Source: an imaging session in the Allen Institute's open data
# When the mouse moves, deeper layer 5 cells gain the most

Layer 5 is the main way out of the visual cortex. In this mouse it did not respond to movement as one unit. Pyramidal cells at the top of the labelled band were only modestly more active when the animal moved than when it sat still. Cells only 100 µm deeper became about three times as active during movement. A slow shuffle did this as well as a fast run, and the cells in between formed a steady gradient.

The recording also caught 35 neurons twice, at the cell body and in the main dendrite above it. And it caught one eight-minute run during which the whole tissue dimmed by more than a fifth, so that cells which were firing more appeared to be firing less.

## The cells and the experiment

Other work has established two broad classes of layer 5 pyramidal cell. Intratelencephalic cells send their axons to other cortical areas and the striatum, and are common in the upper part of the layer. Extratelencephalic cells are larger, tend to lie deeper, and reach the thalamus, superior colliculus and brainstem. Both send an apical trunk towards the brain surface, where it collects input from distant areas. The Rbp4-Cre line used here labels both classes, in this case with the calcium indicator GCaMP6f.

A 108-day-old female mouse, head-fixed on a running disc, watched films for 76 minutes with no task or reward. Fifty-five stretches of film were shown once each. In the middle of the session, one 81-second film was shown 20 times. A two-photon microscope sampled eight planes in primary visual cortex, each 400 µm across, about 9.5 times a second. The planes lay 25 µm apart, from 250 to 425 µm below the surface. These depths are shallow for layer 5, so the cells' identity rests on the genetic label, and the bottom of the layer may not have been reached.

The top plane cut mostly through trunks. From 300 µm down there were 216 active cell bodies, counting each neuron once even if it appeared in two planes. I call the 82 at 300–325 µm upper cells, the 57 at 350 µm middle cells, and the 77 at 375–425 µm deep cells. Their apparent diameter grew from about 16 µm at the top to 20 µm at the bottom.

Activity here means calcium transients: brief rises in brightness that stand well clear of the noise and the surrounding background. These probably mark bursts of spikes, with most single spikes missed. The typical cell made 1.5 transients a minute and spent 3% of its time in one.

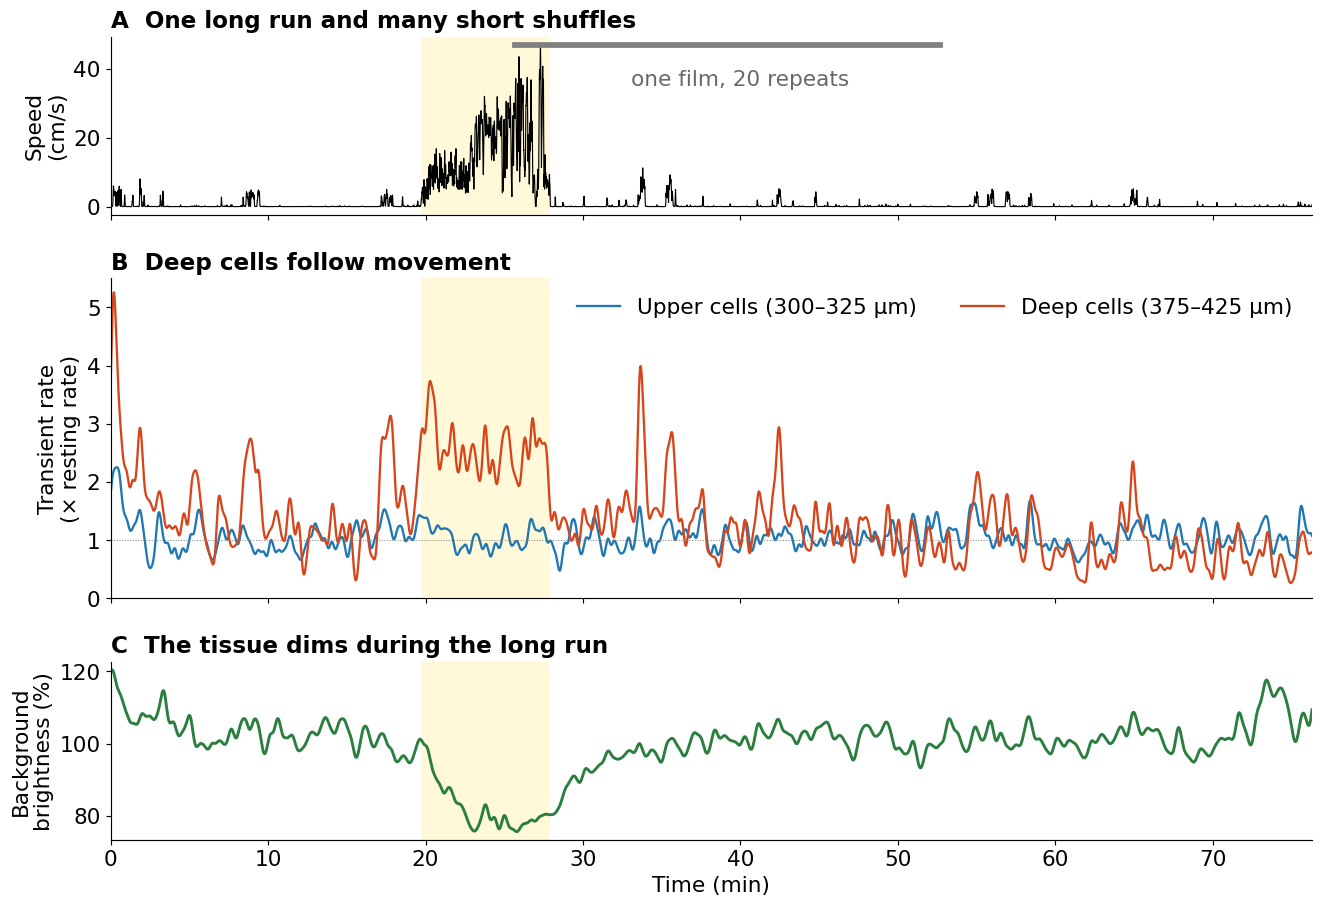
Leaving aside twitches and transitions, the mouse sat fully still for 51 minutes and moved for 13 (panel A). About five of those minutes were short shuffles at around 3 cm/s. The rest was a single run of 74 metres, shaded in the figure. Deep cells followed both kinds of movement, while upper cells changed much less (panel B).

## The effect of movement grows with depth

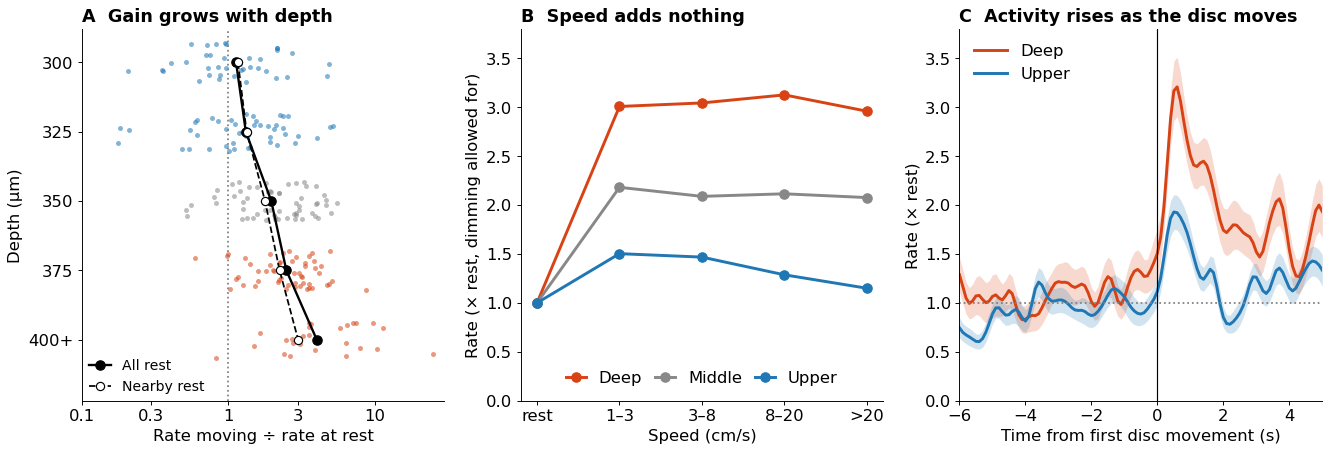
Across the population, movement raised the rate from 1.4 to 2.5 transients per cell per minute. That average hides a steep gradient (panel A, one dot per cell). The rate during movement was 1.1 times the resting rate at 300 µm, 1.3 times at 325 µm, 1.9 times at 350 µm, 2.4 times at 375 µm and 3.9 times below that.

Of the 77 deep cells, 56 were significantly more active during movement and none was less active. Of the 82 upper cells, 21 were more active and 8 less. Deep cells gained more than upper cells in every one of the 16 bouts that lasted at least five seconds.

The deepest cells went from 0.6 to 2.2 transients a minute, while the topmost cells went from 1.6 to 1.8. Movement thus shifted the balance of bursts towards the deeper cells. Much of their apparent quietness at rest was optical, however. Early in the session, and seen with equal clarity, the deepest and topmost cells rested at 0.8 and 1.2 transients a minute.

The films do not explain the gradient, since it was the same when moving and resting were compared at identical moments of the repeated film. Nor does the poorer view of deep tissue: with all cells degraded to the clarity of the deepest, the gain still ran from 1.4 to 4.3.

A slow drift of focus did contribute. In cells seen in two planes, the lower signal fell about fourfold relative to the upper one over the session, whereas movement itself hardly changed that balance. Deep cells faded as time went on, and most movement came early. Measured against rest periods close in time, the gain ran from 1.1 to 3.0 (dashed line), or from about 1.4 to 3.3 with clarity matched as well. A measure that also counts faint, uncertain events gave only 1.1 to 2.0, so the effect is strongest for large bursts. The gradient is firm, but its size is approximate.

My guess is that it reflects a changing mixture of the two cell classes. In slices of prefrontal cortex, acetylcholine excites the brainstem-projecting class more than its intratelencephalic neighbours (Gulledge, 2024, Journal of Neuroscience). If the same holds here, movement would selectively open the route from visual cortex to subcortical targets. The larger cell bodies at depth fit this idea, but no axons were traced.

## Deep cells signal that the mouse is moving, not how fast

Once the dimming described below is allowed for, deep cells were at about three times their resting rate when the disc crept along at 1–3 cm/s. Above 20 cm/s they were still at three times (panel B). Middle cells stayed near twice their resting rate at every speed. Upper cells were, if anything, less active at speed, falling from 1.5 times rest to 1.2. Without that allowance, every tier was somewhat less active at high speed than at low speed. Nearly all the fast running came from the one long bout.

The raised activity lasted through all eight minutes of that run. It ended quickly after a typical bout. Over 32 stops, deep cells fell from 2.4 times rest in the last seconds of movement to 1.2 times two to five seconds afterwards.

This looks like a switch of state. Cholinergic axons in mouse visual cortex are known to carry just such an on-or-off locomotion signal, and stimulating them strengthens the responses of layer 5 cells (Yogesh and Keller, 2024, eLife). Acetylcholine is therefore a plausible cause. Noradrenaline or input from motor areas could do the same, and with no pupil measurement available, arousal cannot be separated from movement itself.

## Even a twitch doubles activity within a second

The mouse moved the disc 75 times after at least five seconds of stillness, typically by only a centimetre or two (panel C). The cells gave no reliable warning. Between two seconds and half a second before the first movement, the population made 1.4 transients per cell per minute, the same as several seconds earlier. Before the 32 larger starts there was a slight rise, from 1.6 to 1.7, but it appeared in only 17 of them.

In the first second of movement the rate jumped to about 2.7, rising in 64 of the 75 starts and peaking after about half a second. Both tiers took part, upper cells at 1.7 times their resting rate and deep cells at 2.6 times. The smaller twitches evoked as large a jump as the larger starts. What differed was how long it lasted. Two to five seconds after a twitch both tiers were nearly back at rest. After a larger start, deep cells were still at 2.4 times rest, while upper cells had fallen to 1.3.

A jolt of the brain is unlikely to be the cause, because these transients had the usual shape and showed up in the cells' dendrites as often as usual. Nor was it simply a striking scene that both excited the cortex and prompted the mouse to move. For the 34 starts during the repeated film, the rate over the first two seconds was 2.5, against 1.6 at the same moments of other repeats. A brief surge of arousal or motor-related input could be responsible. So could an eye movement that accompanies the twitch and shifts the film across the retina.

## A long run dims the tissue while the cells fire more

Over the first three minutes of the long run, everything in view grew darker (first figure, panel C). The resting brightness of cell bodies fell by a median of 23%. All 216 cells dimmed, as did the dendrites and the background in all eight planes. Structures that almost never produced a transient dimmed by the same proportion. The short shuffles produced nothing comparable.

Recovery was slow. In the first half minute after the mouse stopped, the tissue was nearly as dark as before. It was halfway back after about a minute and a half, and took more than five minutes to recover fully.

By average fluorescence, 191 of the 216 cells appeared to be suppressed during this run. Yet about two-thirds of those cells made more transients than at rest. The population rate was 2.3 against 1.4 a minute, even though dimming made transients harder to see.

The uniformity and slowness point to something other than spiking. A simple shift of focus should have brightened some cells and dimmed others. My best guess is extra blood in the light path. Changes in blood vessels are known to alter two-photon signals even from a fluorescent protein that ignores calcium (Yogesh and colleagues, 2025, eLife). At the start of running, however, that study found a brightening of around 1% in the upper layers, far smaller than this change and opposite in sign. A change in cell acidity, or a widespread fall in steady background firing, cannot be excluded. This happened once, and no vessels were measured.

## Unreliable cells give a readable account of the film

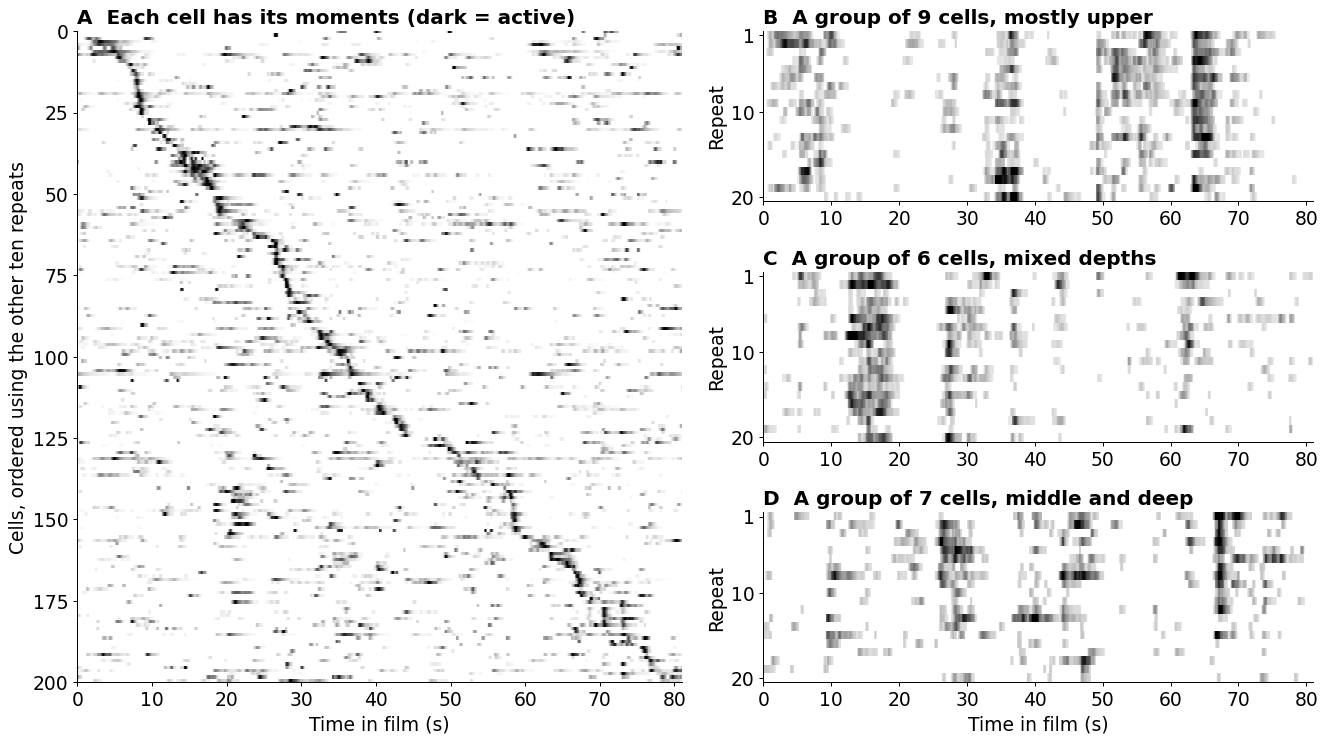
Nearly all the cells were visual: 200 of the 216 followed the repeated film more consistently than chance. Each had a few preferred moments, and its average response was above half its peak for a total of only about 1.7 of the 81 seconds. Together these moments covered almost the whole film (panel A). The order in the figure reflects when each cell's preferred scene arrived. There was no sign of activity sweeping through the layer, since shared rises in deep cells lagged those in upper cells by 2 ± 13 ms.

Single cells often missed their cue. At its best moment, the typical cell produced a transient on 35% of repeats, against 3% at an arbitrary moment. Only 16 cells managed 80% or more. Even so, one second of population activity identified which of the 81 seconds was on screen 62% of the time, where chance is 1.2%.

Movement altered the pattern without making it unreadable. Within the first nine repeats, the patterns evoked by the same second of film correlated at 0.32 when the mouse was moving both times and 0.33 when it was resting both times. They correlated at only 0.22 when it was moving once and resting once. Yet patterns learned at rest identified the scene on the two mostly running repeats 57–58% of the time, about as often as on resting repeats.

Uneven gain across cells changes who is loudest, but it accounted for at most about half of that drop in similarity. The remainder suggests that cells also answered somewhat different moments of the film, perhaps because gaze shifts during running. The code also weakened with time, from 67% correct in the first five repeats to 51% in the last five. Because the focus was drifting and deep cells were fading, this cannot be credited to habituation or learning.

## Small, scattered groups act together

Most cells were nearly independent. The average pair correlated at 0.016, and the strongest shared pattern accounted for under 3% of the variation in activity. Against this background, 179 of about 22,500 well-separated pairs correlated above 0.2 during the films shown once. No pair did so when the cells' records were shifted in time.

Sixty-five cells fell into 11 loose groups of 4 to 12 members, though the count depends on where the line is drawn. These groups held together in the repeated film, which played no part in defining them (panels B to D show three of the clearest). Members tended to prefer the same scenes: their average responses correlated at 0.18, against 0.006 for other pairs.

They also tended to succeed and fail on the same repeats. On resting repeats their fluctuations correlated at 0.08. The figure was 0.013 for other pairs, and 0.036 for outside pairs with equally similar scene preferences. Members were not close neighbours, lying a median of 168 µm apart against 194 µm for any two cells.

Part of layer 5 here looks like a set of small interleaved teams. Shared input, or selective connections among similarly tuned cells, would both explain this. So would small eye movements that carry a feature into or out of the view of several cells at once.

## The apical trunk echoes the cell body's larger bursts

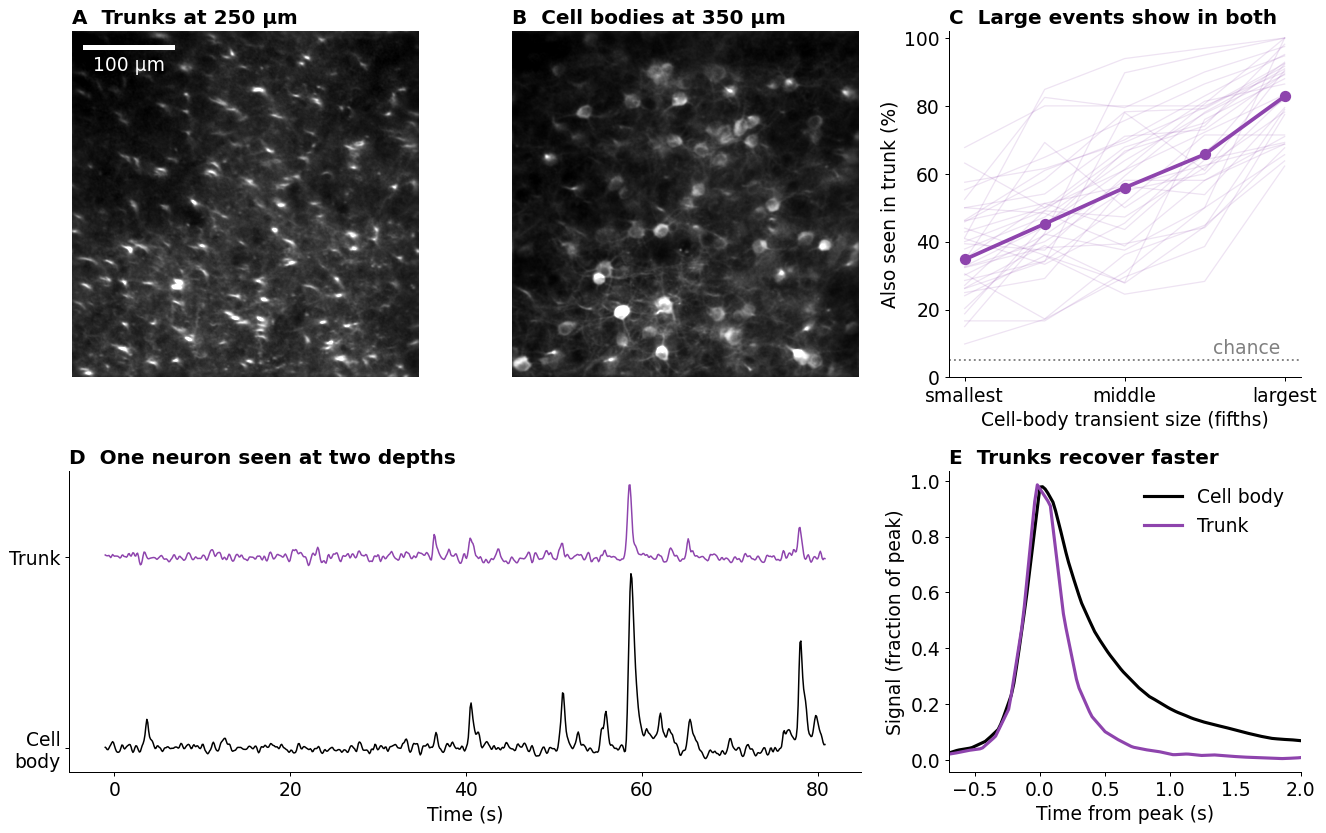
The trunks at 250 µm ran at a common slant of about 30 degrees (panel A). Following that slant downwards often led to a cell body with matching activity (panels B and D). Of 246 candidate pairings along the slant, 50 matched, against none of 219 in the opposite direction. This gave 35 distinct neurons seen at two points a median of 116 µm apart. The pairing is inferred from position and activity, so it favours well-coupled cells.

The relationship was lopsided. Of the trunks' transients, 87% came with a signal in the cell body, rising to 96% for large ones. Only 57% of cell-body transients were visible in the trunk. That share climbed from 35% for the smallest fifth to 83% for the largest (panel C).

The two compartments rose together, but the trunk recovered faster in all 35 neurons. It fell to half its peak in 0.20 seconds, against 0.38 seconds for the cell body (panel E; 0.14 and 0.24 seconds without smoothing). A thin process has more membrane for its volume and can probably pump calcium out sooner.

These results fit spikes that start near the cell body and spread up the trunk, admitting more calcium when they come in fast bursts. A similar asymmetry has been described between cell bodies and apical dendrites in this area (Francioni and colleagues, 2019, eLife). Some of the missing trunk events here must simply have been lost in the noise of so small a structure.

Trunks shared their own cell body's sensitivity to movement, with a rank correlation of 0.73 across neurons. That supports a real difference between cells, because all the trunks were seen in one plane. They did not independently confirm the depth gradient, but 23 of the 35 came from cell bodies at a single depth.

One result departs from the Francioni study, which found coupling unchanged by locomotion. Here, for a cell-body transient of a given size, the trunk's signal was a median of 16% smaller during movement, and was reduced in 27 of the 35 neurons. Drift does not explain this, since the reduction was 28% against rest periods close in time. Spikes might be less tightly bunched during movement, when cell-body transients were about 12% broader, or the dendrite might be more inhibited. Because brain motion could also blur a thin trunk more than a cell body, it is only a lead.

## What this adds up to

In this one mouse, layer 5 described the films through rare bursts, some shared within small, scattered groups of cells, and the larger bursts reached well up the apical trunk. Behaviour set how much each depth took part. Upper cells answered the start of a movement and then stayed only modestly above rest, while deep cells held about three times their resting rate for as long as it lasted. If those deep cells are the ones that project to the midbrain and brainstem, then those targets hear far more from visual cortex in a moving animal, while its cortical targets receive a steadier stream. Labelling the cells by their targets would test that directly.

